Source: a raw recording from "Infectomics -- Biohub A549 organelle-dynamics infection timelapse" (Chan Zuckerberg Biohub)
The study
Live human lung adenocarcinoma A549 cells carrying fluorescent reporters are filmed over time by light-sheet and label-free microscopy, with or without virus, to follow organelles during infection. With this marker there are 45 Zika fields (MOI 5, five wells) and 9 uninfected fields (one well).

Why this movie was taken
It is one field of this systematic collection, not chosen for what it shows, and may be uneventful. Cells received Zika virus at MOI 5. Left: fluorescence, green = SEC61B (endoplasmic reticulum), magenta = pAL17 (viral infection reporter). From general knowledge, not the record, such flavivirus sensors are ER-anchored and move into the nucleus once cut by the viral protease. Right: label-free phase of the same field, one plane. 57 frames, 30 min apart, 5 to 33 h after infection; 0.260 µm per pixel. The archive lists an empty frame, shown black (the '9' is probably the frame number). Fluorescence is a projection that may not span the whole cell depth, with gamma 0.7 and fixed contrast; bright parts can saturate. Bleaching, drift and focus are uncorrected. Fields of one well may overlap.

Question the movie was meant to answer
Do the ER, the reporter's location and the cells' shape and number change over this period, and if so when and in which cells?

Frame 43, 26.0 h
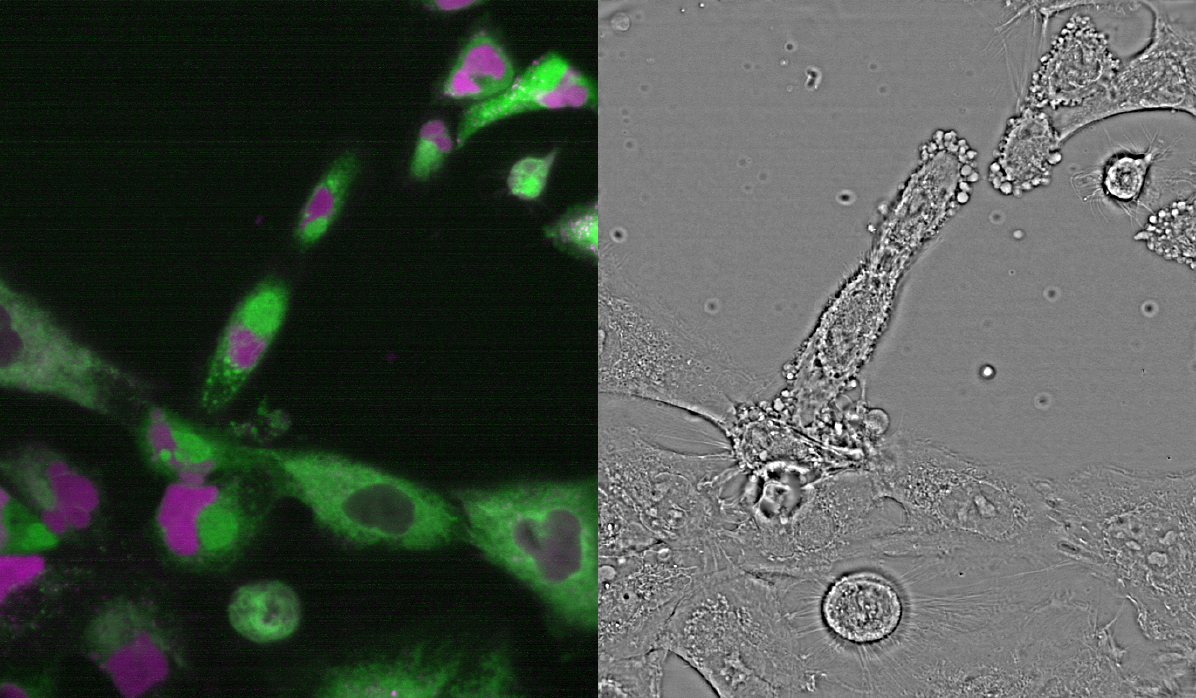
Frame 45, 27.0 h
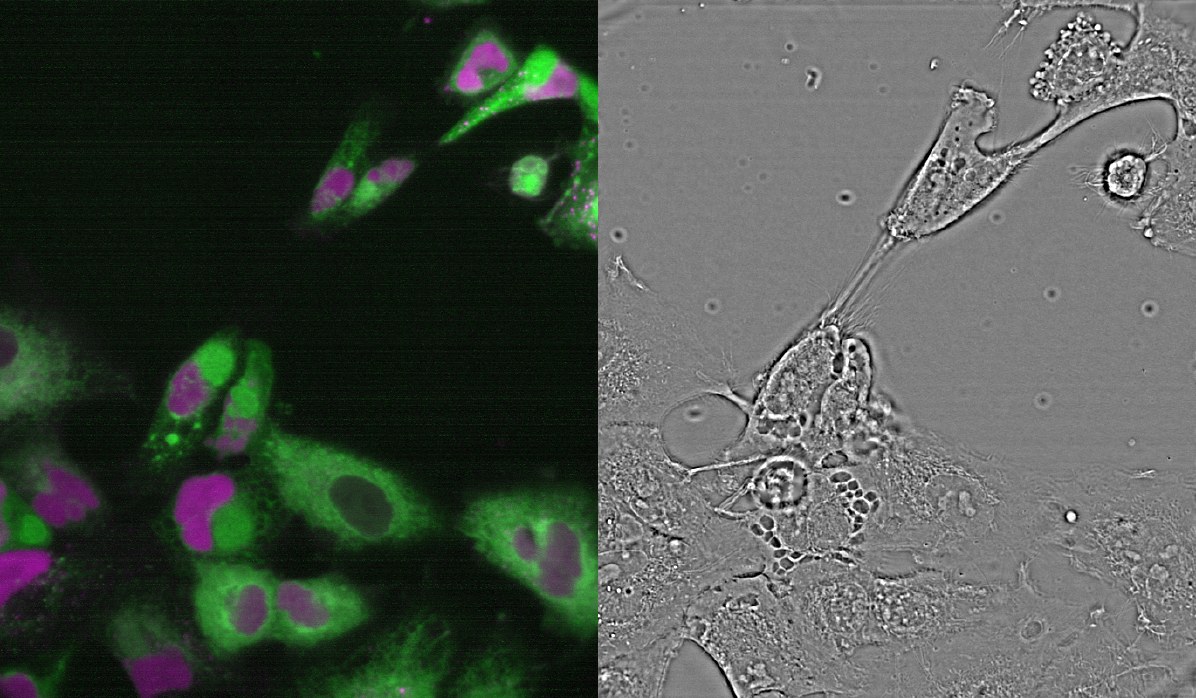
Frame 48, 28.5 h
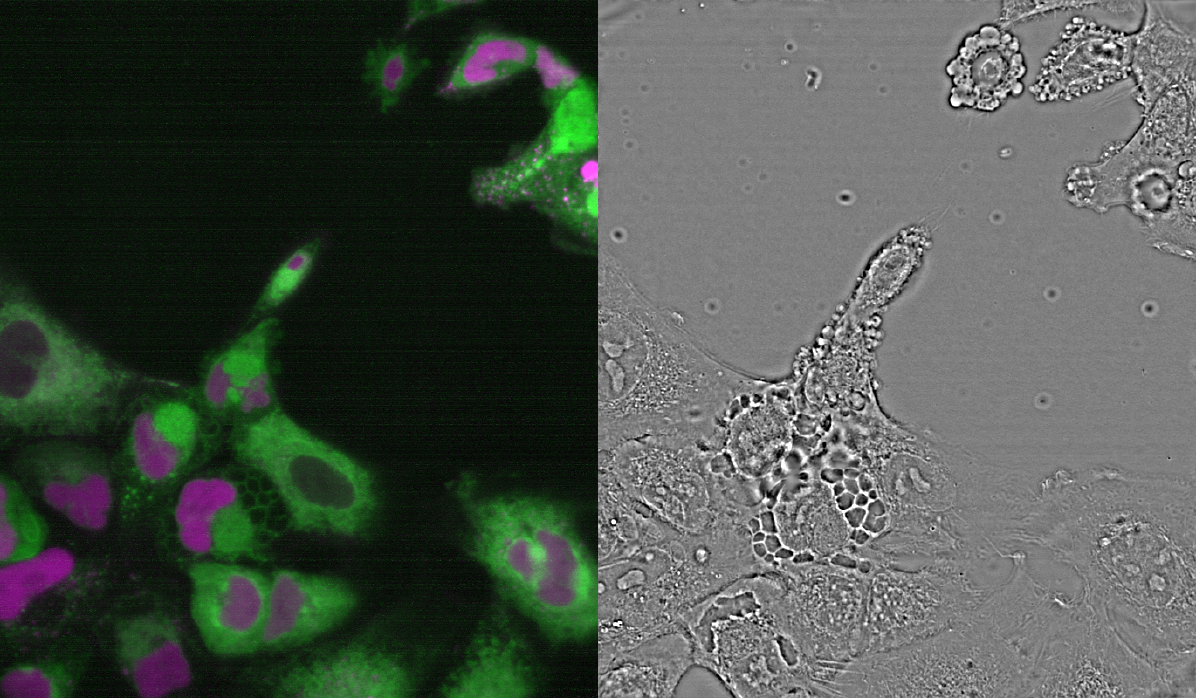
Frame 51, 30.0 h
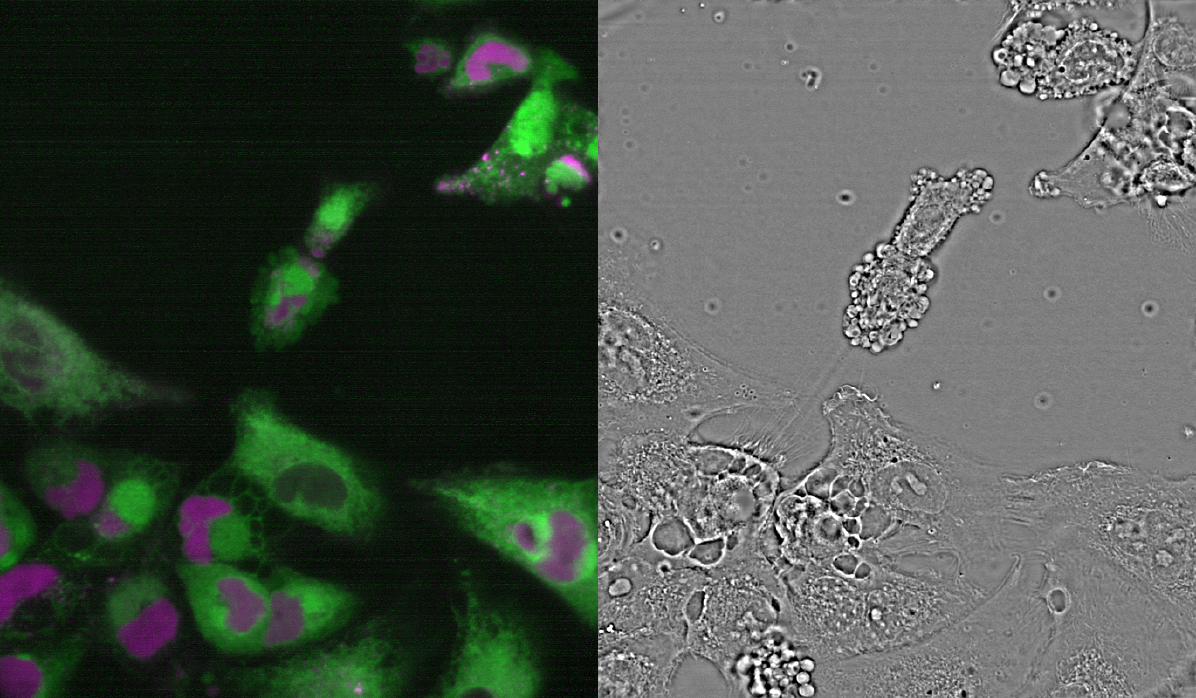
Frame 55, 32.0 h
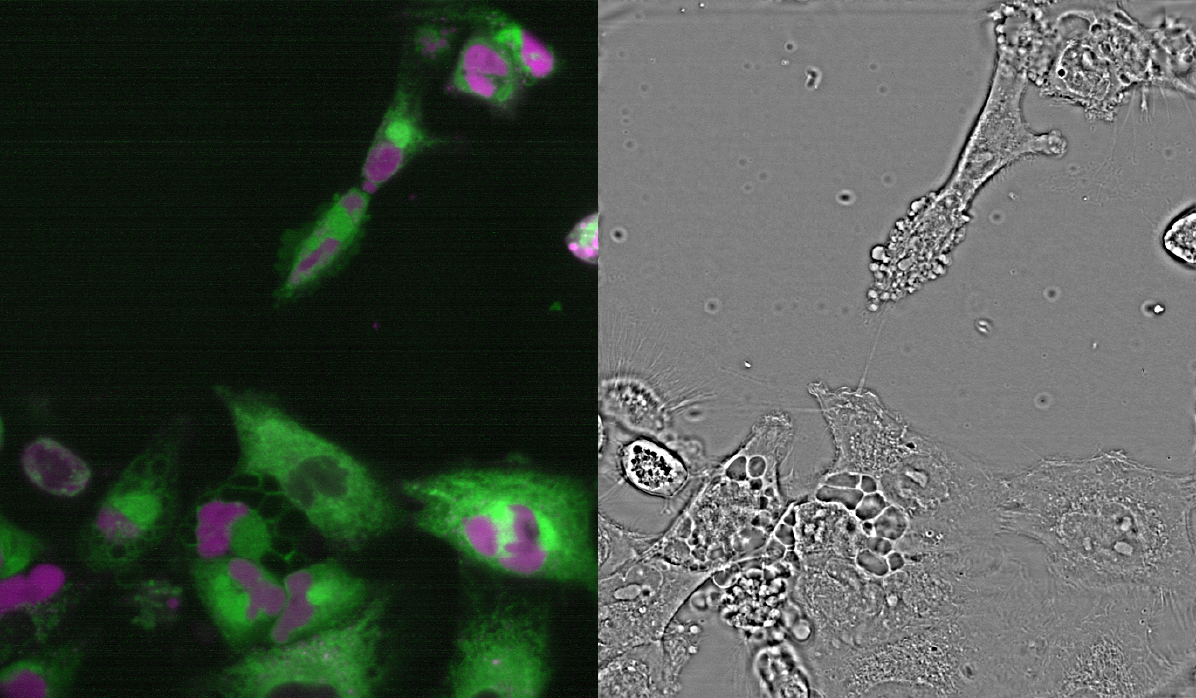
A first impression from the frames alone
ER packing survives nuclear emptying, is lost at metaphase-like rounding, and returns in both daughters. Seen: the ER crescent is still present at 25.5 h after the nuclear reporter has dispersed, is absent in the sphere at 26 h and in the spreading daughters at 27 h, then dense ER re-forms in both by 32-33 h. At the end the denser ER lies on the outer sides of the pair, with both nuclei bent and close to the shared boundary, a roughly mirror-like arrangement. Inference: mitotic ER remodelling may dissolve a viral ER compartment, and inherited viral material may rebuild it with sister-correlated polarity. Reorganization of ER at mitosis is established; its effect on Zika compartments in a followed lineage is less explored.

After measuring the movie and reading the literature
Packed ER through division of Zika-infected cells
In four followed divisions of Zika-infected cells, the packed endoplasmic reticulum beside the nucleus was still visible at the rounded stage in three, and it grew back as a compact clump in both daughters in only two.

What cannot be tested here comes first: there is no viral marker, no centrosome marker and no full volume, and rounded cells lose most of their signal from the projection. Cause and viral identity are therefore inferred.

An infected cell that converts late builds a dense ER crescent beside its nucleus from about 20 h and divides at 25-26.5 h. The first reader saw the crescent survive nuclear breakdown, vanish in the round cell, and return in both daughters. With display gamma undone, dense ER covers 196 um2 at 25.0 h and 113 um2 at 25.5 h, when the nucleus has opened. In the sphere at 26 h a bright band of 49 um2 is still visible, so it is not absent, but two thirds of the cell's ER signal has left the projection. Both daughters hold dense ER at 26.5 h (92 and 29 um2). The low point is after division, at 27 h (13 and 9 um2, barely above an uninfected division), and part of this fall is brighter surrounding cytoplasm. Small foci persist and grow to 63 and 24 um2 by 32 h; the left one then falls back to 24.

Counting this cell, four infected divisions were followed in three wells. Dense ER was visible at the rounded stage in 3 of 4. A compact mass came back in both daughters in 2 of 4. In A3 a mass of about 75 um2 survives nuclear breakdown, fades while both colours fall together, and is 82 um2 in one daughter an hour after division; the sister showed none while in view. In B4 the crescent is dense at metaphase (72 um2), then falls to control-like values in both daughters; the left soon has a large mass, while the right shows none at first and grows one over hours. That right daughter speaks for rebuilding, and the A3 daughter for survival. The second A3 cell keeps fragments when round and later has a mass in one daughter, by eye. Two uninfected divisions and one reporter-negative division showed no mass.

The best reading is reduction and reshaping at mitosis, partial carry-over, and regrowth, often with unequal shares. Complete dissolution followed by rebuilding remains possible for some daughters. The mirror-like arrangement is real in this pair but untested, and a B2 pair lacked it.

The masses match published live Zika ER clusters, and aggresome-like Zika clusters are known in A549; aggresomes can pass to one daughter. What is left as new is following such a mass through division, in four cells. A volume recording with a viral replication marker would settle it.

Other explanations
1) Dissolution, then rebuilding from inherited viral proteins (first reader), about 25%. For: B4 right daughter at f24 (0 um2), main trough, 3-5 h regrowth. Against: main foci never zero; A3-A full-size return within 1 h (f35 to f37). 2) Mass intact but outside the projection when the cell is round, about 20% as the whole story. For: green AND reporter fall together in A3-A (green 2116 to 307, red 1381 to 221, f32-35) and main green falls by two thirds at f43. Against: main and B4 daughters are flat afterwards yet show little compact mass. 3) Ordinary mitotic/post-mitotic ER: may explain the f44-f49 perinuclear foci; does not explain the later compact masses, absent in the measured control. 4) Mirror placement from inherited viral material: not supported. Only by eye; main and B4 outer-facing, but the B2 pair (divided before masses formed) was not mirrored; ordinary sister polarity suffices. No angle test was done.

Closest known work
Nearest: PMC10754076 (opened, passages): Zika gathers ER into perinuclear main replication compartments, 50-300 um2, by growth, merging and convergence from about 16 h, live in HeLa. Same structure, growth and timing; none of the passages returned follows a division. What is left as new is only the behaviour through mitosis and the share per daughter. PMC13288479 (opened, passages): Zika and West Nile vesicles cluster at the MTOC of A549 cells as aggresome-like, vimentin-caged bodies; no division followed in the passages read. PMC1750924 (opened, passages): cells with aggresomes divide and one daughter inherits the aggresome; like A3-A, but polyglutamine protein, no virus. PMC9640912 (opened): live dengue ER reporter; no match for mitosis, division or daughter. Abstracts only: PMC13337110 and PMC4554919 (normal mitotic ER redistribution and partitioning), PMC5180086 (Zika mitotic abnormalities in neural progenitors).

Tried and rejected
Automatic round-cell finder returned mostly non-dividing or dead cells, so divisions were found by eye; the count is neither exhaustive nor blind. The median-based metric failed in A3-A when the reporter dispersed (nuclear mask swallowed the cell) and was replaced by fixed thresholds. It also gives 0 um2 for the left B4 daughter at f30, where a mass is plain by eye, because the mass raises the median; the B4 f23-24 lows may be partly this for the left daughter, not for the right. A3-B was measured with both daughters pooled and no nuclear exclusion (dense fraction 0.23 before, 0.21 round, 0.10 at f40, 0.29 at f57), so it is not comparable with the control and its one-daughter mass is by eye. The early B4 division (f16) had no prior mass and was not used. The mirror claim was not tested statistically.

